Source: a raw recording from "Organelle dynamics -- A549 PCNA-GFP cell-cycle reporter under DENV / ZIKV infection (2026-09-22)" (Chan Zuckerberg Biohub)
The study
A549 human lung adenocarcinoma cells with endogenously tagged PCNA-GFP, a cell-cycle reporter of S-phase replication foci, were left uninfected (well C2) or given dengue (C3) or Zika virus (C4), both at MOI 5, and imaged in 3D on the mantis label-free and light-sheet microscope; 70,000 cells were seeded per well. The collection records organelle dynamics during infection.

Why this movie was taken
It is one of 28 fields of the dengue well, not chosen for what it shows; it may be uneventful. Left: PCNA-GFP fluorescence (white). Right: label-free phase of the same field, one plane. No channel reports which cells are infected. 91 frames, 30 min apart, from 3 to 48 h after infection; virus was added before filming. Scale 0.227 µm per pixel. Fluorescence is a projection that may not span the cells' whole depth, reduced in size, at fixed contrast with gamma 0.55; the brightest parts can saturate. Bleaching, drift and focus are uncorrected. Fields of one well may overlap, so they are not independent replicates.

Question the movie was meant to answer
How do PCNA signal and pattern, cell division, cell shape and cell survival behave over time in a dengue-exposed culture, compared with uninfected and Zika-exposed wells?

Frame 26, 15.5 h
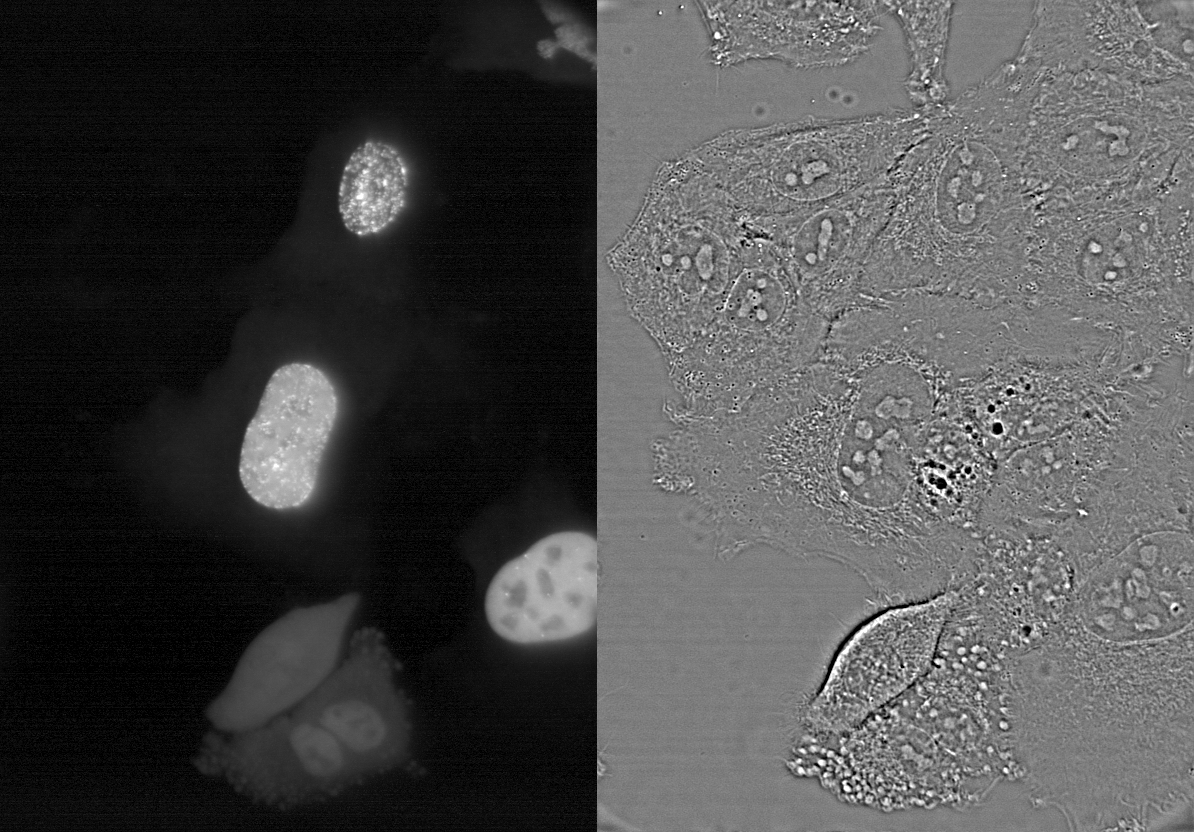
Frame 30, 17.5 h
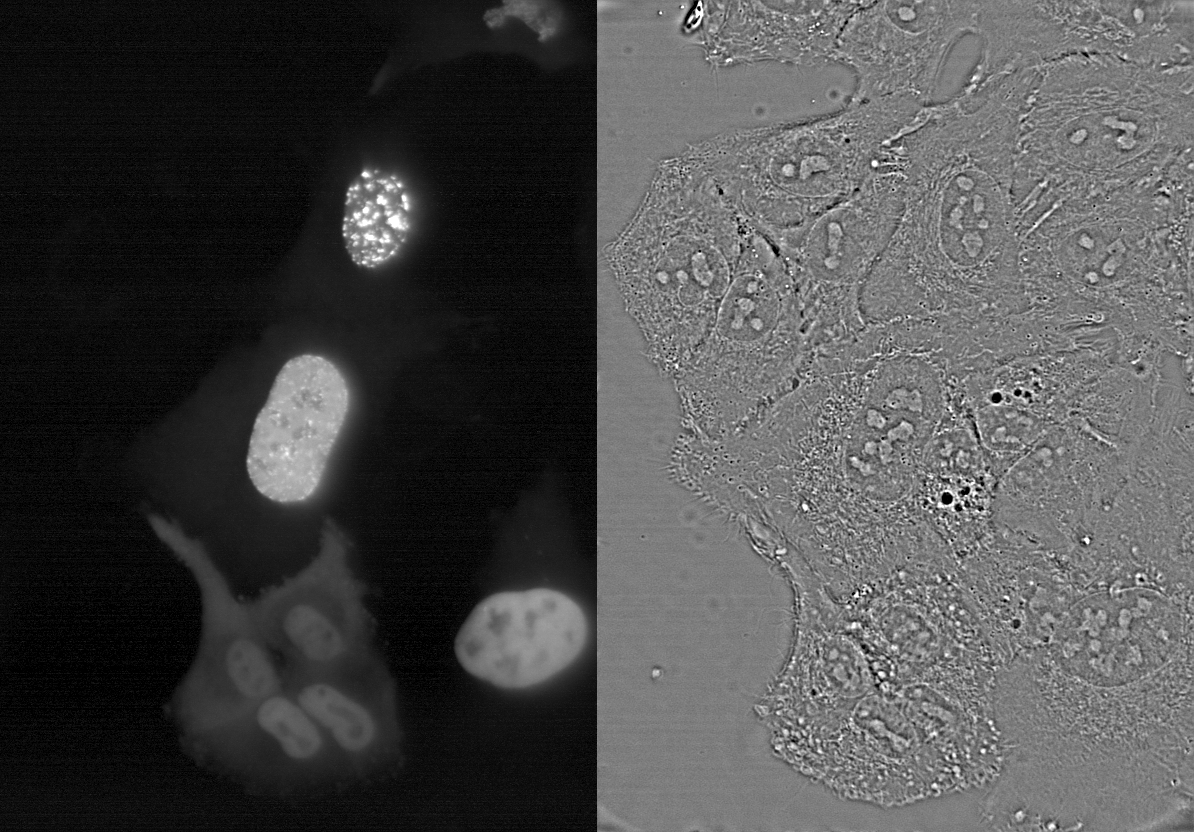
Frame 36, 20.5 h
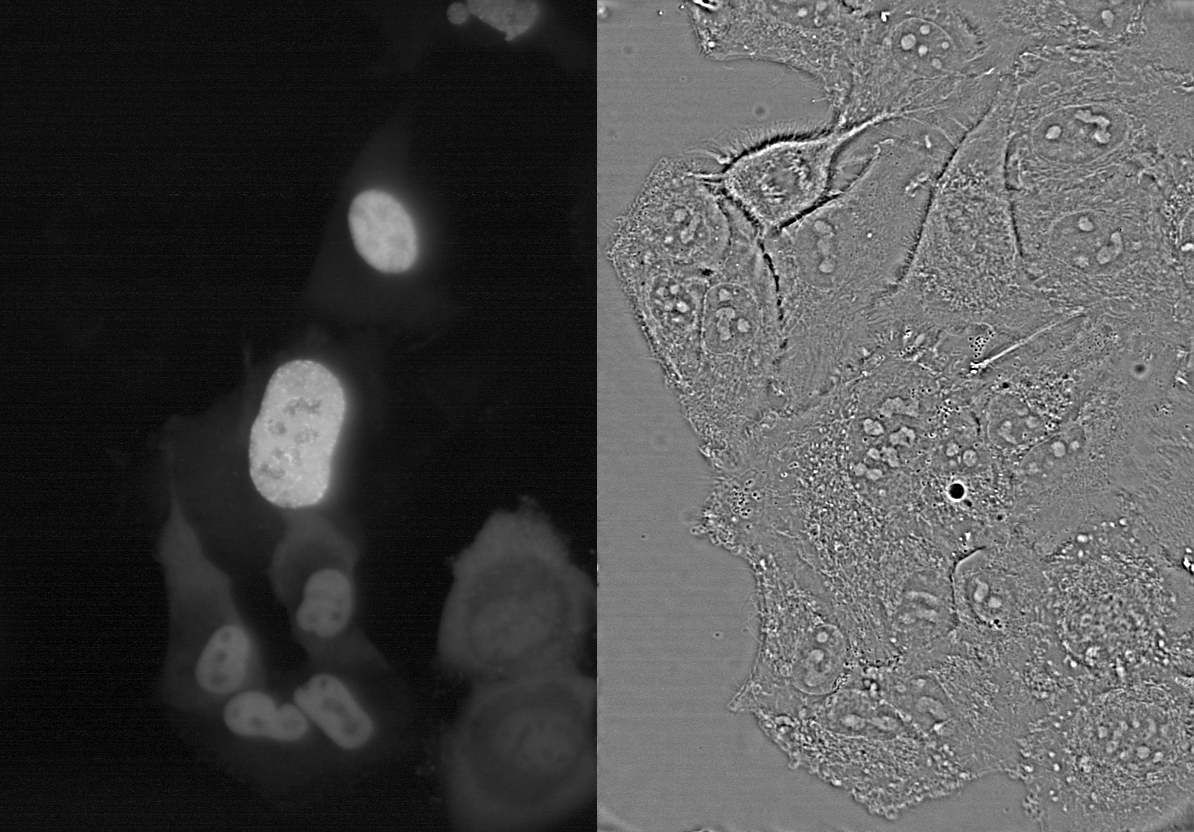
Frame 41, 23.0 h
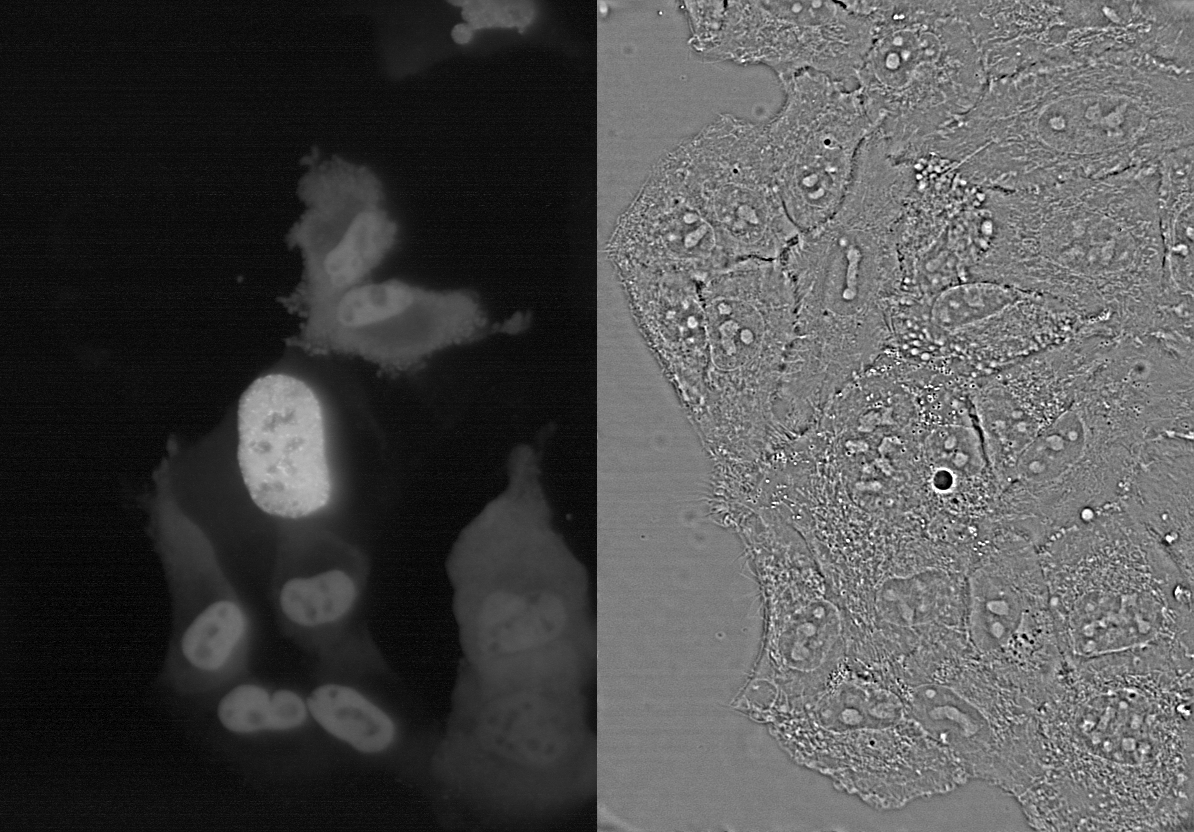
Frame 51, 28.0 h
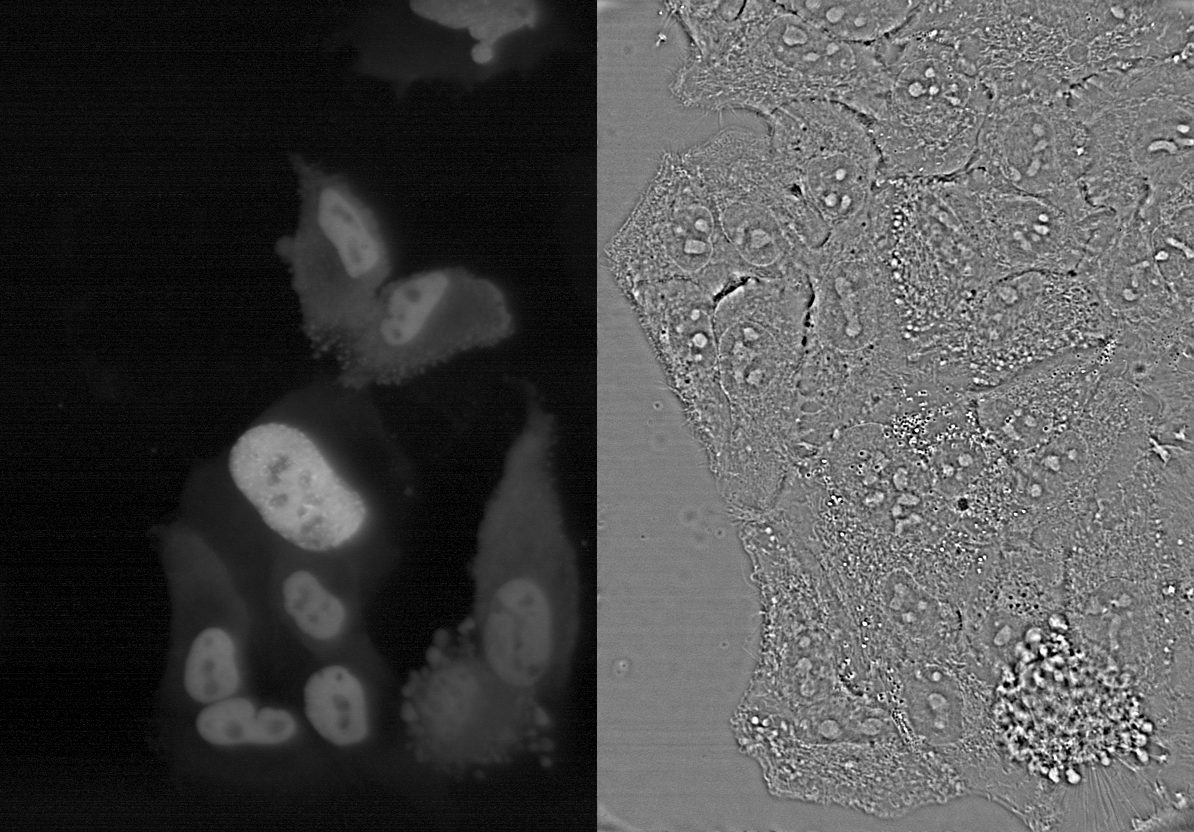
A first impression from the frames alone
Every tagged daughter stays focus-free while untagged neighbours keep dividing. Seen: after mitoses at 14-21.5 h none of the eight daughters regains replication foci, some for about 32 h, although their mothers replicated in the same field. Untagged neighbours divide repeatedly to 48 h. The notes report that uninfected tagged daughters mostly re-enter S phase within 8-13 h. Established: a long focus-free, low-PCNA state after mitosis fits prolonged G1 or p21-driven quiescence. Inference: exposure may act on daughters born after infection is established, so a cell in S phase at the time of infection finishes its cycle but its daughters do not start another. The tag or light dose may sensitise these cells, because the untagged cells do not show it.

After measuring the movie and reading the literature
No visible replication in eight dengue-field daughter cells
In one dengue-exposed field, four cells copied their DNA and divided, but none of their eight daughters was seen to start copying again and six were dead or breaking up by 48 h, whereas 13 of 15 daughters followed in three uninfected fields restarted about 4-19 h after birth; whether the virus caused this is untested.

What is not tested comes first: no channel shows which cells are infected, there is one well per condition, and neither DNA synthesis nor p21 was measured. Cause and mechanism are therefore inference.

A cell copying its DNA gathers PCNA into bright spots. In this dengue-exposed field four tagged cells did so and divided at 14-21.5 h. None of their eight daughters was seen to do it again. One died about 9 h after birth, leaving seven informative; six of the eight were dead or fragmenting by 48 h. In three uninfected fields 13 of 15 followed daughters regained foci about 4-19 h after birth. By mother the contrast is 0 of 4 against 8 of 9 (p=0.007). The tracks were hand-picked and scored unblinded.

Several results weaken the claim. Two uninfected daughters stayed smooth for about 25 h, and other uninfected cells showed no foci for most of the film. In one further dengue field a daughter did begin S phase; in the other a pair was followed only about 15 h before death. Across all three dengue fields 1 of 11 daughters entered S (by mother 1 of 6 against 8 of 9, p=0.011). A coarse whole-field texture measure separates the main field from controls but not the other two dengue fields.

Could the image processing have made this? The projection may not span the whole cell, and reduced size could hide very fine foci. Yet the same processing shows foci in the mothers in this field and in dim control daughters; the dengue daughters keep sharp nucleoli and steady PCNA. Sampling every 30 min could miss only a very brief S phase. Excerpting matters more: I opened three of 28 dengue fields and three of 28 uninfected ones, so the counts describe these fields only.

The proposed rule, that S-phase cells finish and daughters do not start, is too strict: one main-field cell lost most foci at about 14 h and never divided, and one dengue daughter did start S. Tag or light alone is unlikely, as tagged uninfected cells cycle. Untagged neighbours divide late, though none was shown to divide twice.

Post-mitotic arrest after replication stress is known, including in A549 with tagged PCNA. What is left as new is seeing it in a dengue-exposed well: a plausible new case of a known kind, worth testing with the full tracked data and infection staining.

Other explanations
1. Ordinary quiescence with small sample or related cells (about 25%). For: 7e and 8f in the uninfected well, and long focus-free cells in C_2_0008. Against: mothers 0/4 v 8/9, p=0.007; 1/6 v 8/9, p=0.011.
2. Well effect other than infection of the cell itself: density, inoculum, medium, secreted factors (about 20%). Cannot be tested with one well per condition.
3. Tag or light sensitises the cells. As a sole cause, against: tagged cells cycle in the uninfected well, if the light dose was equal, which the record does not state. A combination with infection is not excluded; uneven infection would also explain why untagged cells divide.
4. Foci missed through projection, focus, scaling or bleaching (about 5%). See full report.

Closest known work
Nearest opened: PMC11876327 (passages read): NSCLC lines including A549 with endogenous mRuby-PCNA; p21-dependent quiescence downstream of replication stress. Same cell line and reporter type; no virus.
PMC5364389 (passages read): RPE1 with tagged PCNA; damage in the mother's S phase raises p21 and arrests daughters in G1 (about 21-22% unperturbed); aphidicolin also gives G2 arrest. Same daughter-level arrest; no virus.
PMC9606669 (passages read): Zika in A549; cites DNA-PK as an early marker of dengue infection. No single-cell cycle tracking in the passages read.
Abstract only: PMC10359942, glucose withdrawal lets mothers finish while daughters become quiescent; PMC3360651, RSV matrix protein causes p53-dependent G1 arrest in A549.
Left as new: the same kind of daughter-level failure seen in a dengue-exposed well. Five searches found no dengue study of this type, which is not proof of absence.

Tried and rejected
Whole-field segmentation oversplits large nuclei and includes debris; used only as a coarse check, and it did not repeat the contrast in the other two dengue fields. A first segmentation run returned nothing. Automatic onsets were overruled by eye where trackers jumped or lagged (6c, 8c; 2L onto its sister); 7b's later track and mH are also unreliable. Bleaching rejected: daughter PCNA did not fall. Tag or light as sole cause rejected by the uninfected wells. C_3_0155 was refused by the opening limit; Zika untested. My earlier statement that all followed control daughters reached a late pattern or division is withdrawn, as it was not counted.

